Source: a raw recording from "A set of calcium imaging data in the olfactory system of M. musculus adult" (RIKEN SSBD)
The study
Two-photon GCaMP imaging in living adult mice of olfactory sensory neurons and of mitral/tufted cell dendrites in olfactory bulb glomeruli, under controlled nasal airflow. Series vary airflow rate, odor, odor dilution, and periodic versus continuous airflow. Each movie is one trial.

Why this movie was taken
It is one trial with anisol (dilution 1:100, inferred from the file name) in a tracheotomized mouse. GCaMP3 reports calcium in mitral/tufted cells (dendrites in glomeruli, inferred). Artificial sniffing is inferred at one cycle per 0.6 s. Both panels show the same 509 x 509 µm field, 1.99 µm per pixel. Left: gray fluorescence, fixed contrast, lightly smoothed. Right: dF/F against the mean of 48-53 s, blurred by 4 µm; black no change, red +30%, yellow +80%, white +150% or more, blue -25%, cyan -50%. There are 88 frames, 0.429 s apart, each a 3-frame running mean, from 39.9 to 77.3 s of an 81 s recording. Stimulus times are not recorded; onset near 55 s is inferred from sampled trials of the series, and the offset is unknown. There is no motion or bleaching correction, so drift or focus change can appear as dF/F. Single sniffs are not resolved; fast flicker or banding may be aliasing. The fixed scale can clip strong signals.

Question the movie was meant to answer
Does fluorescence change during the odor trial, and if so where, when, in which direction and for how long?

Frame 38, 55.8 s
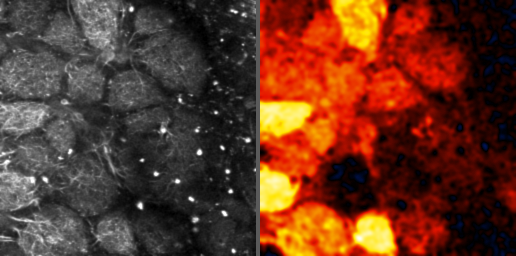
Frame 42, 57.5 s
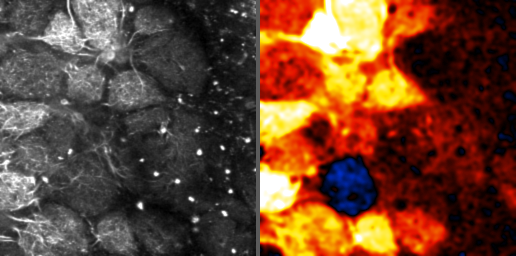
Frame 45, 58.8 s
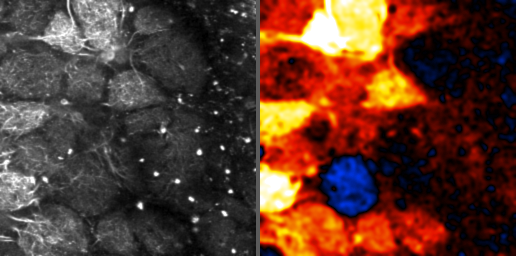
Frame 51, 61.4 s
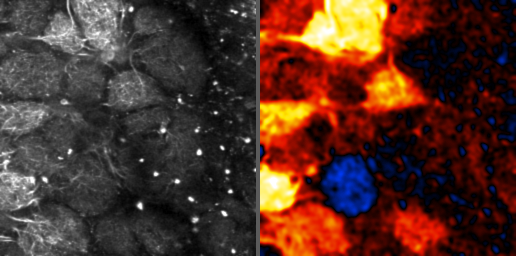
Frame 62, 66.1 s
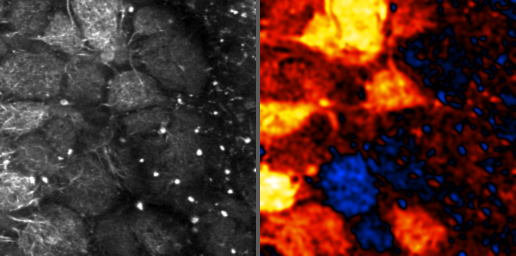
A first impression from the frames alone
One glomerulus passes through excitation, mild suppression and a delayed second activation at about half its odor peak. Seen: the tufts exceed +140% early, are almost gone by about 61.4 s, form a distinct territory below baseline by 64-66 s, then cross to positive at about 68.3 s. They keep rising to about +75% by 70.9 s and are still at about +36% at 77.3 s. The second activation starts about 1 s after the probable offset and builds over 2-3 s, too slowly for clearing odor and opposite to GCaMP decay. Established: mitral/tufted cells can rebound after inhibition, external tufted cells burst, and some receptor neurons show off-responses. Inference: the suppression is too shallow (about -5%) to make simple post-inhibitory rebound an obvious cause of so large an after-response. A receptor-neuron effect is a serious alternative, such as relief of depolarization block or antagonism as concentration falls. In that case the early collapse and the late return would share one cause: too much odor during the plateau and the preferred concentration passing twice.

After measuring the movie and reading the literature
A smell patch switches back on afterwards
In one trial, 1 of 18 measured odor-processing patches in a mouse's olfactory bulb lit up when the odor probably arrived, faded to slightly below rest, then lit up again to about half strength for about nine seconds after the odor probably ended; the cause is unknown.

This is one trial with no replicate and no record of when odor or airflow changed, and the one mechanistic prediction that could be tested came out negative.

A glomerulus is where sensory axons sharing one receptor meet the dendrites of the mitral and tufted cells that carry the signal on. One small glomerulus at the lower edge passes through three states. It responds early and strongly (+144% at 56.2 s, a lower bound because the display clips), fades with a time constant of 1.5 s, and sits slightly but reliably below rest until 67 s (4.5 baseline SD). It then climbs to +75% at 70.9 s and is still at +35% when the movie ends. The gray panel agrees. Drift is at most 0.35 pixel, stable cell bodies hold their brightness, and the on and off maps inside the glomerulus match (r = 0.92). The running mean cannot make a second peak 14 s after the first.

It is rare in this field. Of 18 territories, 16 were excited and 4 of these collapsed; only 1 of the 4, this one, re-activated strongly. One other glomerulus re-activated without collapsing.

The first reading placed the recovery a second after the offset. It leaves its trough at 67.4 s, the frame in which persistently active glomeruli begin to fall. Offset itself is inferred from that fall. The build-up takes about 2 s and the decay about 10 s, while another glomerulus clears with a time constant of 0.54 s, so activity probably continues.

The cause cannot be told. If too much odor silenced the glomerulus and the preferred concentration returned during washout, early or quickly collapsing glomeruli should rebound most. Across 16 they do not (rho 0.08 and -0.18). Simple rebound fares no better: the most suppressed glomerulus only returns to rest. Yet the staggered late peaks and published non-monotonic glomeruli (PMC11908152) keep the concentration account alive at about 35%, level with release from inhibition.

Activation after odor is known. It was seen in 2% of 91 glomerular regions in PMC3578271, and lasts seconds in the nearest paper, PMC13066794. That paper stresses separate on and off groups, but mentions transitions from one to the other. What remains is a well-measured single case of on, below rest and on again. The source paper was not accessible and its Figure S4 may show this trial. Repeats, a dilution series with an odor monitor, and sensory-axon imaging would decide.

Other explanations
1. Release from odor-evoked inhibition, perhaps with bulb or cortical persistence (about 35%, not separable from the leading account).
For: the target leaves its trough as others fall; PMC13066794 proposes such release for glomerular OFF responses. The first reader's 'too shallow' argument is weak, since detector offset and low resting fluorescence compress the trough (inference).
Against: B (row 185, col 88), the most suppressed at -0.15 to -0.17, returns only to rest (late level +0.02).

2. Depolarization block or antagonism in sensory neurons specifically (about 12%, within the leading account).
For: joins collapse and return in one cause.
Against: no sensory-neuron data; the same failed correlations.

3. Airflow or pressure change at odor-off, or a second odor pulse (about 10%).
For: neither was recorded.
Against: only 2 of 18 territories rise by more than 0.3, with different peak times.

4. Other or mixed causes, such as external tufted cell bursting (about 15%): no evidence for or against here.

5. Spontaneous event (about 4%).
For: single-glomerulus fluctuations exist (B +0.10 at 39.9 s, K +0.06).
Against: far smaller, and none above +0.03 in the target pre-odor.

6. Drift, focus, bleaching or display (about 1%): controls; gray panel agrees.

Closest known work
Nearest: PMC13066794 (opened; passages and discussion read). Mitral/tufted glomeruli in Thy1-GCaMP6f mice. Same: glomerular OFF activity lasting seconds and rebound after suppression. Differs: ON and OFF sets are nearly exclusive and anticorrelated; here one glomerulus does both, though its discussion mentions transition from ON excitation to OFF activation. Left as new: the on, below-rest, on-again course within one glomerulus at 1:100 anisol, seen once.

PMC3578271 (opened): OFF responses in 3% of juxtaglomerular cells and 2% of 91 glomerular regions; inhibited cells sometimes rebound. Differs: synthetic dyes; the three-phase course was not found in the passages.

PMC11908152 (opened): increasing-then-decreasing concentration responses in mitral/tufted glomeruli. Supplies a mechanism; no offset responses found in the passages.

PMC8059884 (opened): transient, suppressive and slowly decaying glutamate signals, matching mitral/tufted calcium; no late second activation found in the passages.

PMC5960692 (opened): odor-specific post-stimulus calcium in fly olfactory neurons; another species.

PMC3610170 (opened): apparent offset responses from sniff bursts in awake mice.

PMC4585128 (opened): no match for offset or rebound.

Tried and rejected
- Drift, bleaching and stable-soma controls: no artefact.
- Light bleed from neighbor N: rejected; N peaks at 68.7 s and falls while the target rises to 70.9 s.
- 'Deeper suppression, larger rebound': fails; B is deepest and ends at rest.
- 'Earlier or faster-collapsing, larger rebound': fails across 16 territories, with or without the target (all p > 0.24).
- The claimed 1 s delay after offset: rejected.
- Earlier draft's 50% for the concentration account: lowered after a check.
- Searches for depolarization block and peripheral adaptation returned no paper testing them in mouse glomeruli. All ten searches were used.
- A check failed for a missing library.

